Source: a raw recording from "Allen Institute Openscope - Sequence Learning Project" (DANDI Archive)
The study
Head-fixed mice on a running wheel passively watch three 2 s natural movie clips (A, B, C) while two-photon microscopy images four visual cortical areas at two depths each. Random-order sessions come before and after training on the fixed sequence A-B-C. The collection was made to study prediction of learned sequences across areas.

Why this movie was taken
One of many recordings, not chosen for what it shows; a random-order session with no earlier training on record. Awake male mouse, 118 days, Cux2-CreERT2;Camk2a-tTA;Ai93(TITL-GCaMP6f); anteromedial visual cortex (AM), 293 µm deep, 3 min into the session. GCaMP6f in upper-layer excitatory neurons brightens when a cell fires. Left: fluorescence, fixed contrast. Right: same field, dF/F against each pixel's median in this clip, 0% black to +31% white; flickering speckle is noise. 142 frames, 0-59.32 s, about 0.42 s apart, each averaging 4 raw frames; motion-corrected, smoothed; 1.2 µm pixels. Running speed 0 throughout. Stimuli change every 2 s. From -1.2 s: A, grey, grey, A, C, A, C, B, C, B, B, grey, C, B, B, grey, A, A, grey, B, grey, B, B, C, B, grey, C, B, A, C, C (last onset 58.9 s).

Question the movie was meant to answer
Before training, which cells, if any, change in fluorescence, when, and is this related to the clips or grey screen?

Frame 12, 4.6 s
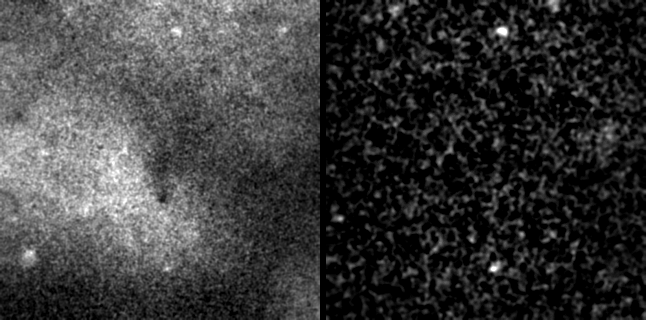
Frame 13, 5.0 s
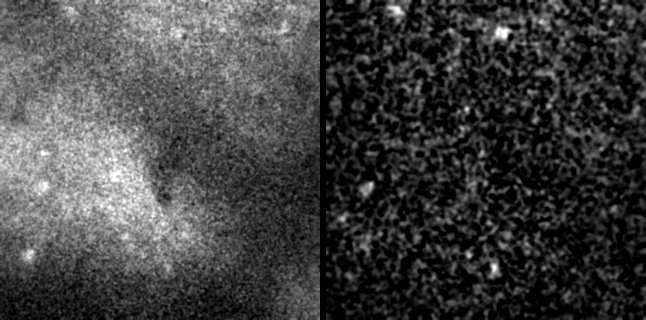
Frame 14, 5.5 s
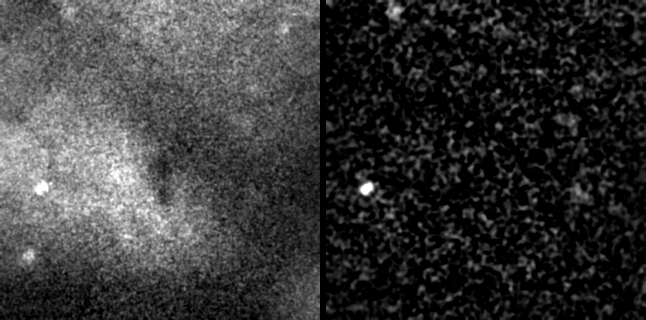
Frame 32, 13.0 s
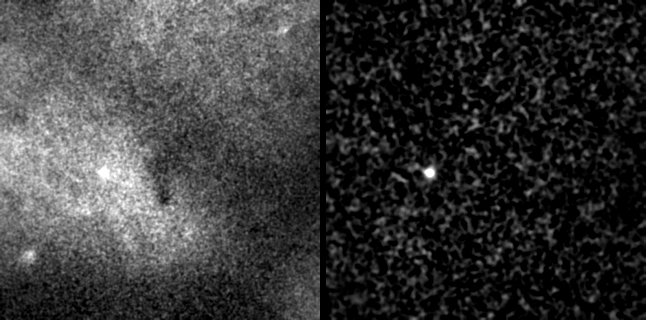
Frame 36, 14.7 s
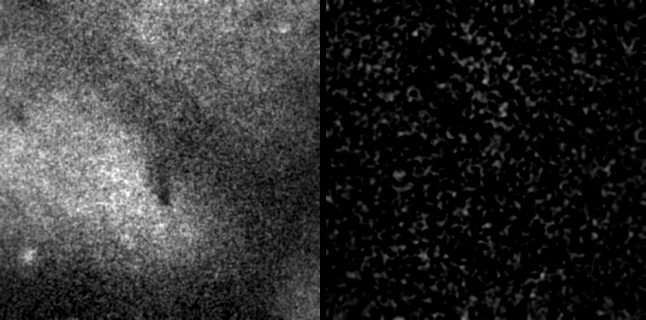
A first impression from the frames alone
Burst onsets seem to cluster just before stimulus changes, whatever the stimulus. Seen: many bursts first appear in the last part of a 2 s slot. Examples are 4.2-4.6 s before A, 12.6 s before B, 16.4 s before B, 26.5 s before B, 30.3-30.7 s before A, 46.3 s before B, 48.8 s before grey, 50.5 s before C, 52.6 s before B (faint) and 58.5 s before C. My rough tally of onsets listed in the notes puts about two thirds of some 27 in the last 0.8 s of a slot, which is 40% of the time. Different cells and different clips contribute, so one clip's late content does not explain it easily. Inference: the population could carry a timing signal for the regular 2 s cadence even though the order is random. Alternatively, if labels mark the start of each four-frame average, some of these could be onset responses that look early. The pattern was noticed afterwards, and co-firing events are not independent.

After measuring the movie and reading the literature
Bursts do not reliably anticipate the two-second changes
Sparse bursts in one minute of a mouse's visual cortex seemed to begin just before each picture change, but the excess (17 of 30 bursts, about 11 expected) is within chance and appears in none of five other recordings, so there is no evidence here that the cells anticipate the rhythm.

The tests that would settle this claim could not be run: unaveraged frames, photodiode-corrected stimulus times, the whole session, and a period without a 2 s cadence. Those that could be run do not support it.

The first reader saw bursts in scattered AM cells that seemed to begin at the end of each 2 s slot, whatever was shown. The bursts are genuine: soma-sized spots brighten 10-30%, with no sign-inverted counterparts at the same threshold and little residual motion.

The timing is much weaker. Chance puts 38% of onsets in the last 0.8 s. The most favourable count is 17 of 30 events, p about 0.06, uncorrected for a window chosen afterwards; the strongest events give 10 of 16, p=0.066, and a broader set 0.37 of 35. A window free to fall anywhere gives p=0.29, and a quarter of other periods do as well as 2 s. Merged into separate episodes, 5 of 10 start late. The detector recovered every injected transient, yet with so few onset frames it would find a true two-thirds bias only about 78% of the time.

Averaging could have produced some of the pattern. Each frame averages 0.42 s. Averages holding at least 0.2 s of the new stimulus carry 9 onsets, 3.2 expected; those ending before the change carry 6, 4.9 expected. Moving labels half a frame cuts the late share from 57% to 33%, although 8 of 12 frames assigned to the reader's list stay late and a weak clustering around the change survives. But this straddling excess does not repeat in the other movies (54 of 498 onsets, 53.9 expected), and that labels mark the start of an average is inferred. Chance is therefore the simpler account; the two cannot be separated in this clip.

None of five other movies shows a significant late excess on the same detector; their mean is 34%, below chance. One V1 peak test gave p=0.040. In four of the five, mean field fluorescence follows the 2 s cycle, highest in the first 0.8 s and lowest in the last 0.4 s; the V1 movie does not, and the main movie only weakly. That is the opposite of anticipation, and what responses to stimulus onset would give, though its cause is untested.

Nearest published work is PMC13496207: pre-stimulus ramping in naive, passive mice in PM and parietal cortex, attributed to relaxation from the evoked state. V1 ramping at baseline is in PMC10849505. The record names no source paper. Nothing new is left to claim, and the conclusion covers one plane, one minute and five comparison movies.

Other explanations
1. Ordinary change responses made to look early by averages that span a change: about 20%. For: 9 onsets against 3.2 expected in averages with at least 0.2 s of the new stimulus; late share falls to 33% on a half-frame shift. Against: not repeated in five movies (54 against 53.9); first full frame not enriched (4 against 6.4); that labels mark the start of an average is inferred from metadata.
2. Late content of particular clips, slow responses or a burst's spontaneous timing: about 10%. For: 6 of 6 grey and 0 of 4 A events late. Against: the grey ones come from about 3 episodes.
3. Anticipation or a cadence signal: about 3%. For: strongest 10 of 16 late (p=0.066). Against: averages ending before the change hold 6, 4.9 expected; 0 of 5 movies repeats.
4. Motion, focus, running: about 2%. Shifts at most 0.5 px, mean running speed 0 (metadata).

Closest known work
Nearest: PMC13496207, passages opened: naive mice passively receiving repeated audiovisual stimuli, layer 2/3 of PM and parietal cortex; pre-stimulus ramping exists before any regular exposure and is attributed to relaxation from the evoked state, not prediction. Same: untrained, passive, medial visual area. Differs: brief stimuli with grey intervals, trial-averaged ramping, not sparse bursts in AM under back-to-back clips. Nothing new is left, because no effect is established here.
PMC10849505, passages opened: V1 layer 2/3 cells ramp to the end of an 800 ms grey period at baseline, unchanged by training. Differs: V1, repeated sequence with a grey gap.
PMC12094227, passages opened: visual-area firing ramps linearly between flashed images and through omissions, also in passive replay. Differs: spikes, trained mice.
PMC8397750, passages opened: sparse, episodic V1 responses to natural movies. Same: sparse bursts during movies. Differs: V1; timing is tied to movie content.

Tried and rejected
Three detectors at several thresholds: no significant late excess in the main movie. Blob count with circular-shift null: nothing. Period scan: 2 s not special. Halves (0.75 of 8, 0.50 of 22) and stimuli: too few events. dF/F-panel excess in rec_16015048: per-frame normalisation artefact, gone without it. My earlier preference for a straddling-average account was weakened because it does not repeat. Cell at (39,190), active in 3 of 6 A slots and above 0.05 dF/F in none of the grey, B or C slots: too few repeats, and picked afterwards. The frame-shuffled movie (22 detections) is not a noise-only control, because shuffling keeps single-frame transients.

